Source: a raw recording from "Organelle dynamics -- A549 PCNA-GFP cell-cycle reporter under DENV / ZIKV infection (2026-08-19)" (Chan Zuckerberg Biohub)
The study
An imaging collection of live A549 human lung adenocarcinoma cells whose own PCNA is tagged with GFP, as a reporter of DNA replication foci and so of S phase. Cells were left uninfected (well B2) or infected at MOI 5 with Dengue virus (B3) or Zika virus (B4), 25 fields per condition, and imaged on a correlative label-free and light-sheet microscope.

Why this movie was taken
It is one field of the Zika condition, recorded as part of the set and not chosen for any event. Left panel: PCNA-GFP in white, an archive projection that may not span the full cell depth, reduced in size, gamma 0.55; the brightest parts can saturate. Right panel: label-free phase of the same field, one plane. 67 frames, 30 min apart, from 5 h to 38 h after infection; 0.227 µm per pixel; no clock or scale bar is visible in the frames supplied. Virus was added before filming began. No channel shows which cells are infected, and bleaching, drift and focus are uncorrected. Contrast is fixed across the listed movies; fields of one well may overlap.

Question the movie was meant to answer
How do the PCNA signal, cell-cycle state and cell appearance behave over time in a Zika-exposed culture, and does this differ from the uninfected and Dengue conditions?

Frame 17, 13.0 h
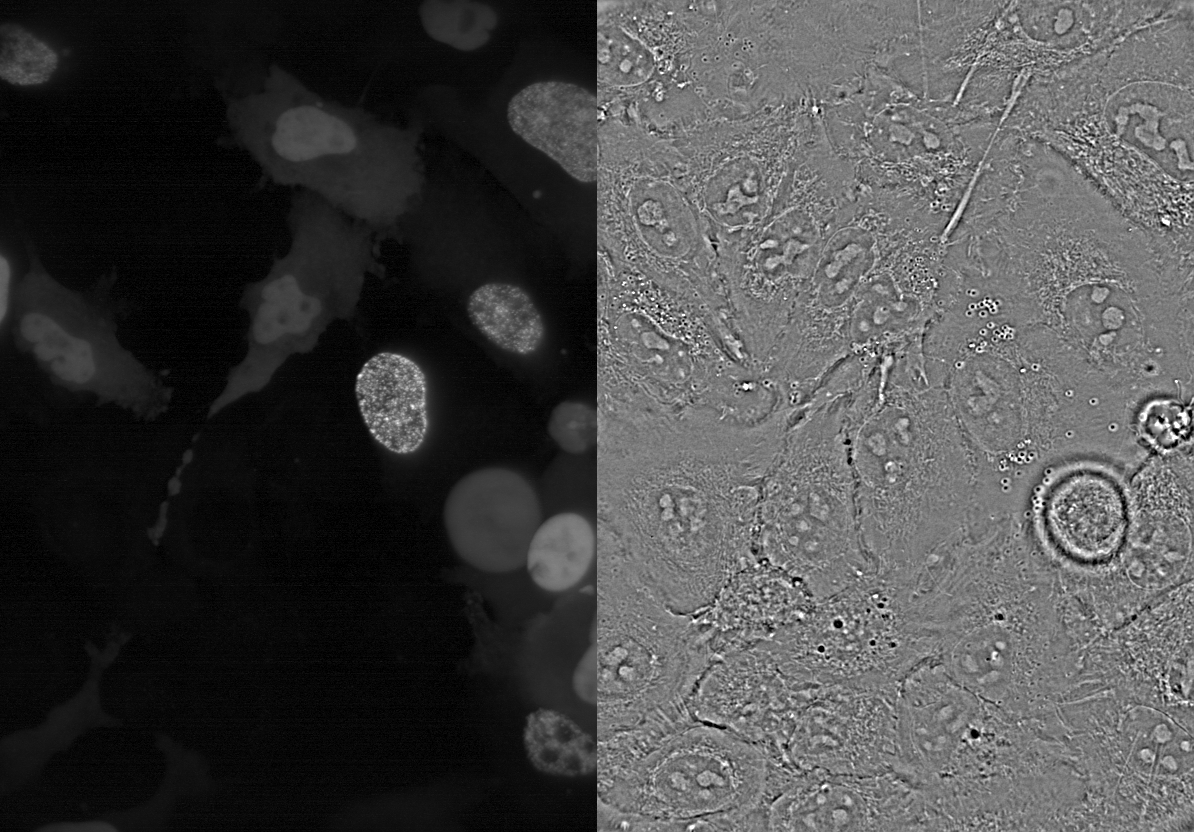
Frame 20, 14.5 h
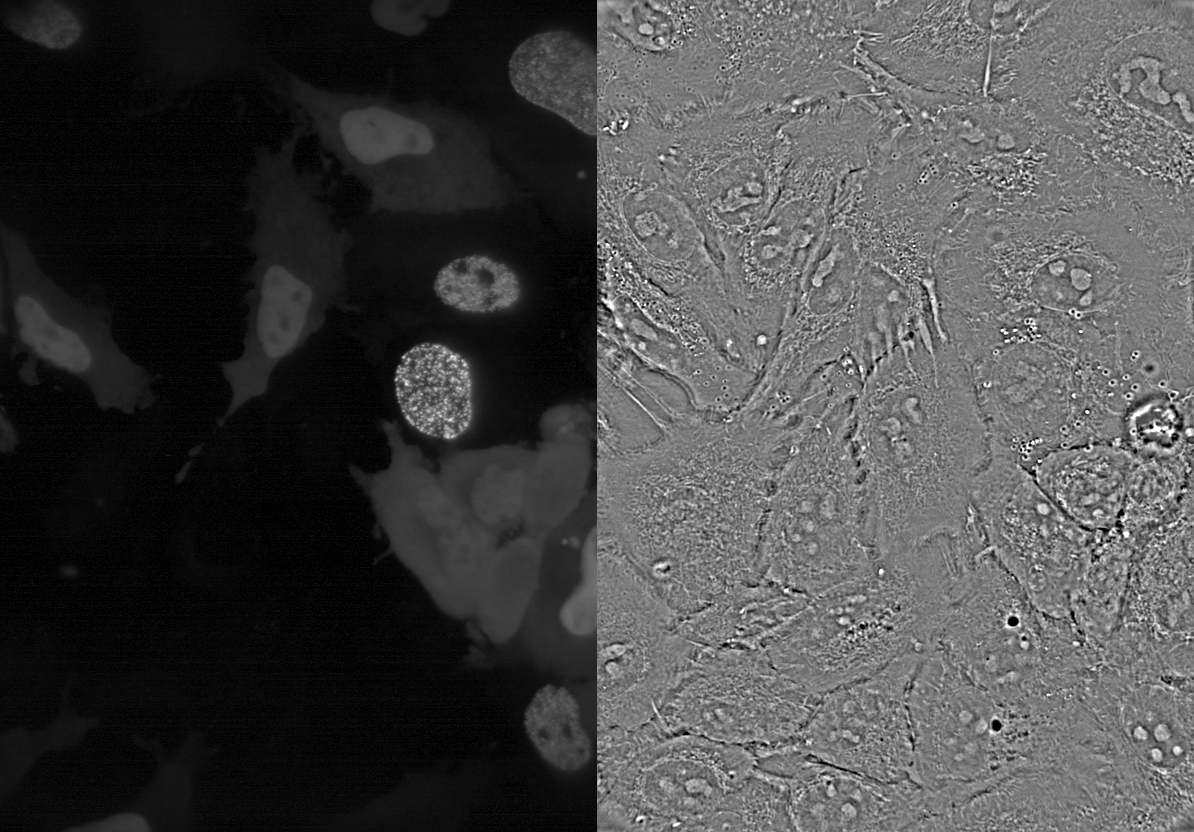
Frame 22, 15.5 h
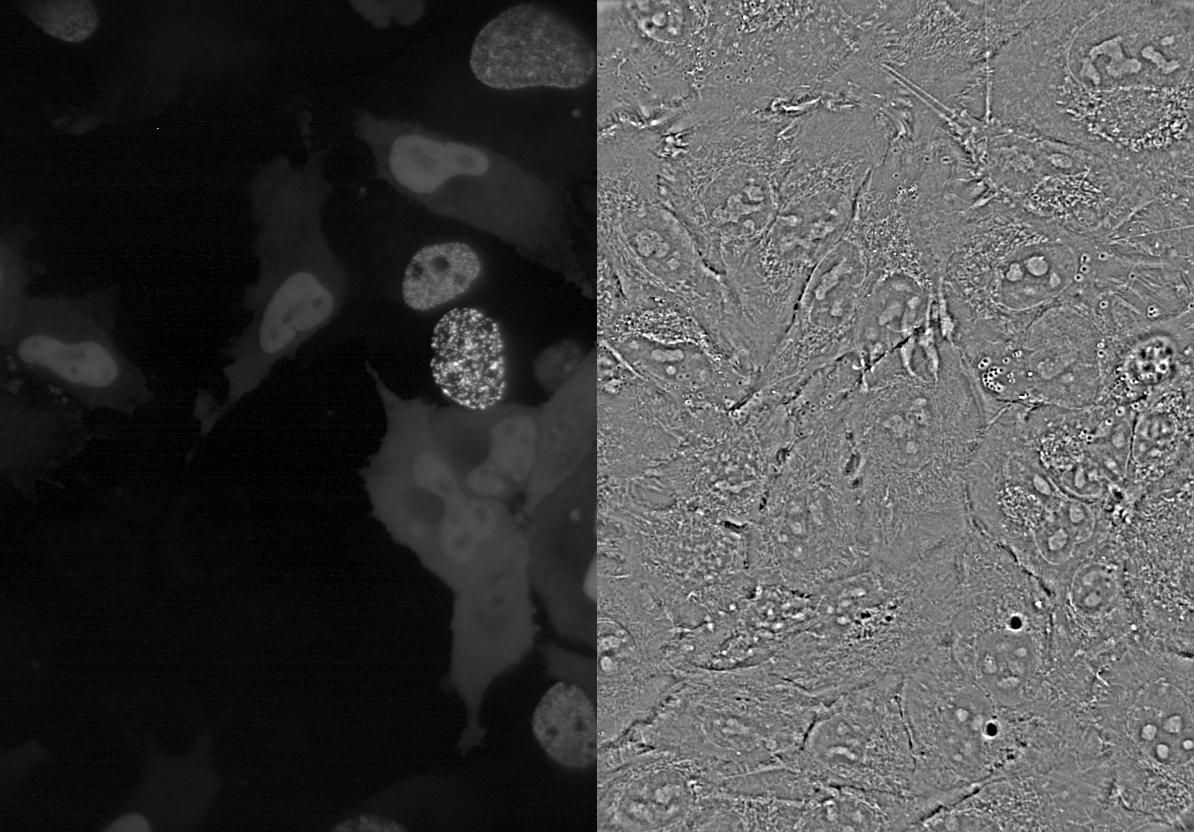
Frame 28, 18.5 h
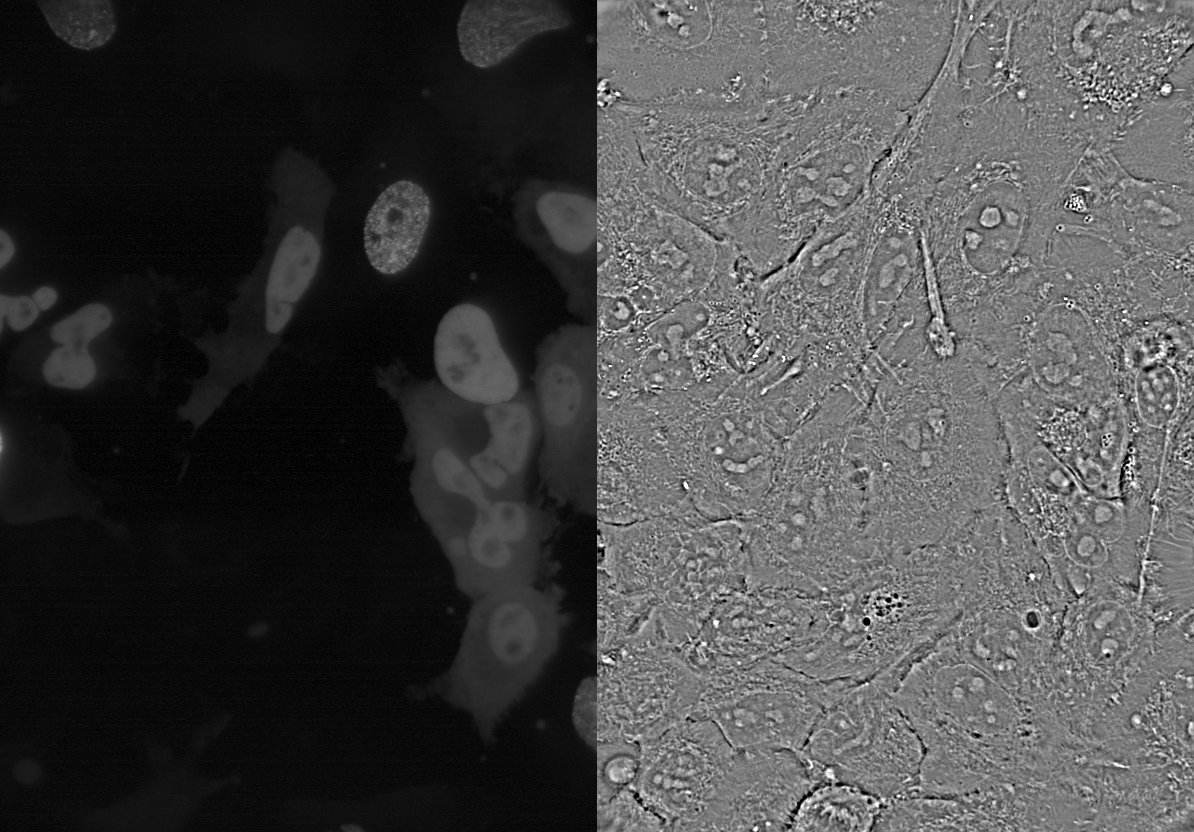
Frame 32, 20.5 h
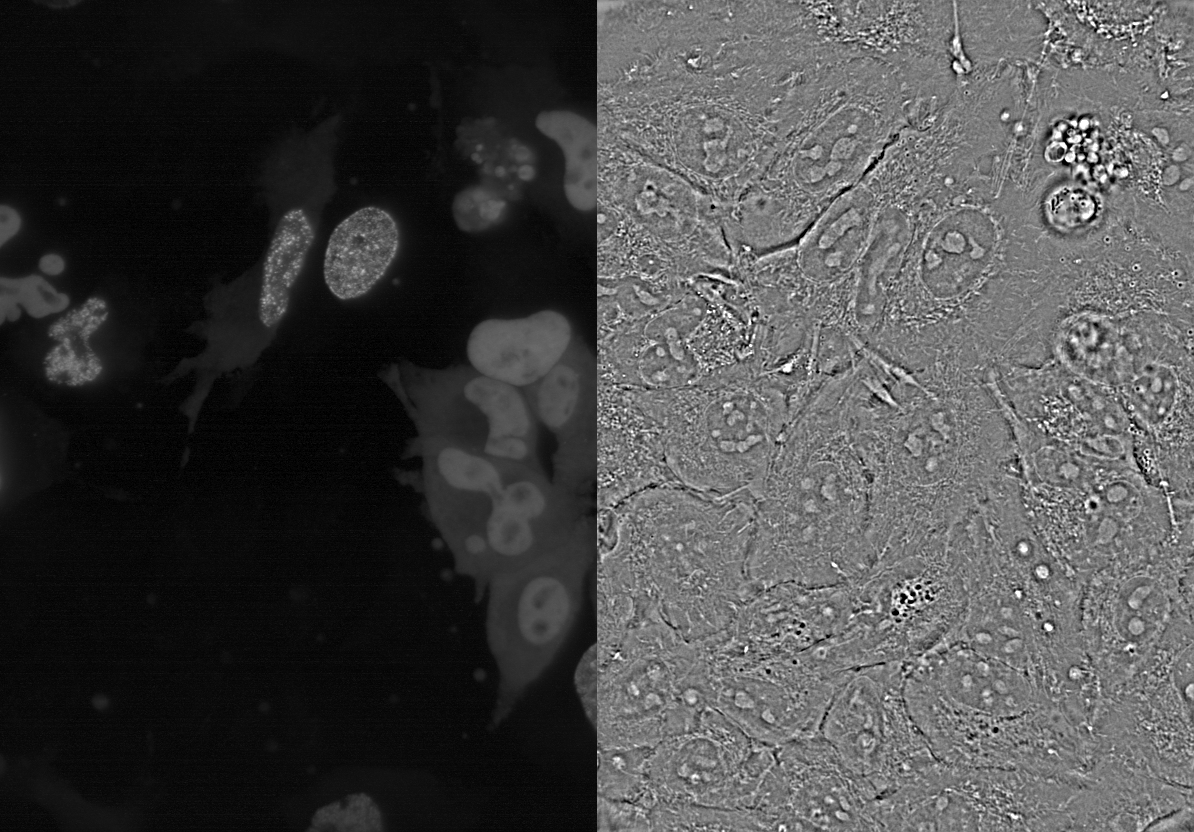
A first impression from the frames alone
One nucleus loses its replication foci, reloads them for about two hours, loses them again, and its cell dies. Seen: foci fill the nucleus until 22.5 h, are nearly gone at 23.5-24.5 h, return across the nucleus at 25.5-26.5 h, and are gone by 27.5 h; the cell collapses at 29.5 h. No mitosis intervenes, and the neighbouring S-phase nucleus keeps sharp foci, so defocus is unlikely. Established: in an ordinary cycle, foci end in a coarse late-S stage and do not return before mitosis. Inference: replication stalled and restarted, DNA re-replicated, or PCNA was recruited to repair sites. One cell cannot separate these.

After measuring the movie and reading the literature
DNA-copying spots vanish, return, vanish; cell dies
In a culture exposed to Zika virus, one cell lost almost all its PCNA replication spots within half an hour, regained many of them about 2.5 hours later without dividing, lost them again, and died; the cause is untested and no second such cell was found.

First, what could not be tested: DNA synthesis, DNA content, damage, infection of this cell, and raw z-slices. The event is therefore firm and its meaning is not. It was seen in one cell, 1 of 122 track fragments in six movies.

PCNA gathers at sites of DNA copying. Foci normally enlarge to a maximum late in S and then disappear (PMC5464964). This cell enters S at 13.0 h and keeps foci for 10 h. Between 22.5 and 23.0 h they nearly all go: the focus index falls from 0.29 to 0.12, detected peaks from 37 to 7, then to none at 24.5 h. From 25.5 to 26.5 h there are 21-31 peaks again; by 27.5 h none; the cell collapses at 29.5 h. A neighbouring S nucleus stays at 0.20-0.25 and the target's nucleoli remain visible, so field-wide focus loss is excluded. The record does not say that the projection spans the whole nucleus, so a depth effect is unlikely but not excluded.

For an interrupted S: 11 of 11 uninfected exits peaked at 0.41-0.60, the target at 0.29; projected nuclear area fell 28% and recovered, with granular material around the nucleus, over the same hours. Against: the index was rising before the loss, and the leftover foci at 23.0 h resemble a normal S end; the 15 h comparison rests on two runs; most of the shrinkage follows the loss; the second loss has none; the granularity measure may include the adjoining cell. I favour a stress episode with partial restart (about 50%) over repair recruitment (20%), re-replication (12%), unlinked checkpoint displacement (10%) and a projection effect (6%).

No second on-off-on nucleus appeared in five other movies; the one automatic hit was debris. Losing foci without a late stage, with no return, is less rare: an adjacent cell here, two nuclei in one other Zika movie and one in the Dengue movie. Not all died soon: one Zika nucleus was intact at f66 and the Dengue nucleus died about 17 h later. None of 11 uninfected exits did so, but the numbers cannot support a virus effect.

No paper accompanies the record. Among openly licensed papers, the nearest opened are PCNA staging, fork-restart failure without the checkpoint and Zika mitotic catastrophe. What remains new is the fall, return and fall of foci within one nucleus without mitosis. Deciding tests: z-slices, sequential EdU/BrdU, RPA or 53BP1, DNA content, and a search of all 75 fields.

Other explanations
1. PCNA recruited to repair sites in a damaged, dying cell (about 20%). For: return is weaker and precedes death. Against: 21-31 foci across the nucleus. No damage marker.
2. S had finished, and the return is re-replication (about 12%). For: rising index and leftover foci before the loss; no mitosis between. Against: no coarse late-S stage; 10 h run. DNA content unknown.
3. Checkpoint or p21-type displacement with fluctuation, unrelated to shrinkage (about 10%). For: the second loss has no shrinkage. Not separable.
4. Depth, focus or projection effect (about 6%). For: a smaller outline could mean a taller nucleus, less well covered by the projection. Against: at f37 area is down only 6% from f36 but peaks fall from 37 to 7; a neighbour at 3074 px keeps 0.21; nucleoli visible. Needs z-slices.
5. Identity swap or other (about 2%). Against: continuous track and nucleoli.
Possible contributing triggers, not scored: squeezing by the adjoining cell (deep indentation comes after the loss); a dying cell nearby at f35-37 (also next to the Dengue cell at f28-29; two cases, could be chance).

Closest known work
Nearest opened: PMC5464964 (passages). Same reporter logic: endogenous PCNA granularity rises to a maximum at the end of S, then falls. Left as new: in one S-phase nucleus granularity falls without reaching the late-S level, returns and falls again with no mitosis. The passages read do not describe this; the whole paper was not read.
PMC7619400 (passages): without the replication checkpoint, PCNA/RFC are sequestered, forks fail to restart, S does not finish, cells die. Drug-induced; not a spontaneous loss and reload.
PMC9093132 (passages): Zika-infected neural progenitors, mitotic catastrophe, fixed EdU labelling. Same virus; other cells; our cell never enters mitosis.
PMC6914801 (abstract only): ATAD5 removes PCNA from stalled forks and aids restart; possible mechanism.
PMC6170572, PMC5655817 (abstracts only): recovery from the brink of apoptosis; no replication readout in the abstract.
PMC3447815 (abstract only): live S staging.

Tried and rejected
First segmentation timed out, replaced. Simple half-maximum track merged target and neighbour from f45; replaced by a check. Loss of total PCNA not claimed: projection does not conserve intensity. The other2 hit (track 17) rejected by eye as apoptotic debris. Nucleus other2 track 15 wavers between 0.125 and above 0.16 before fading; it never goes off in between, so it is not counted as on-off-on. An earlier draft said that all cells losing foci without a late stage died: wrong, this other2 nucleus is still intact at f66, and the Dengue nucleus died only about 17 h later. A virus effect is not claimed: the infected counts are small, fields may overlap and tracking is incomplete.

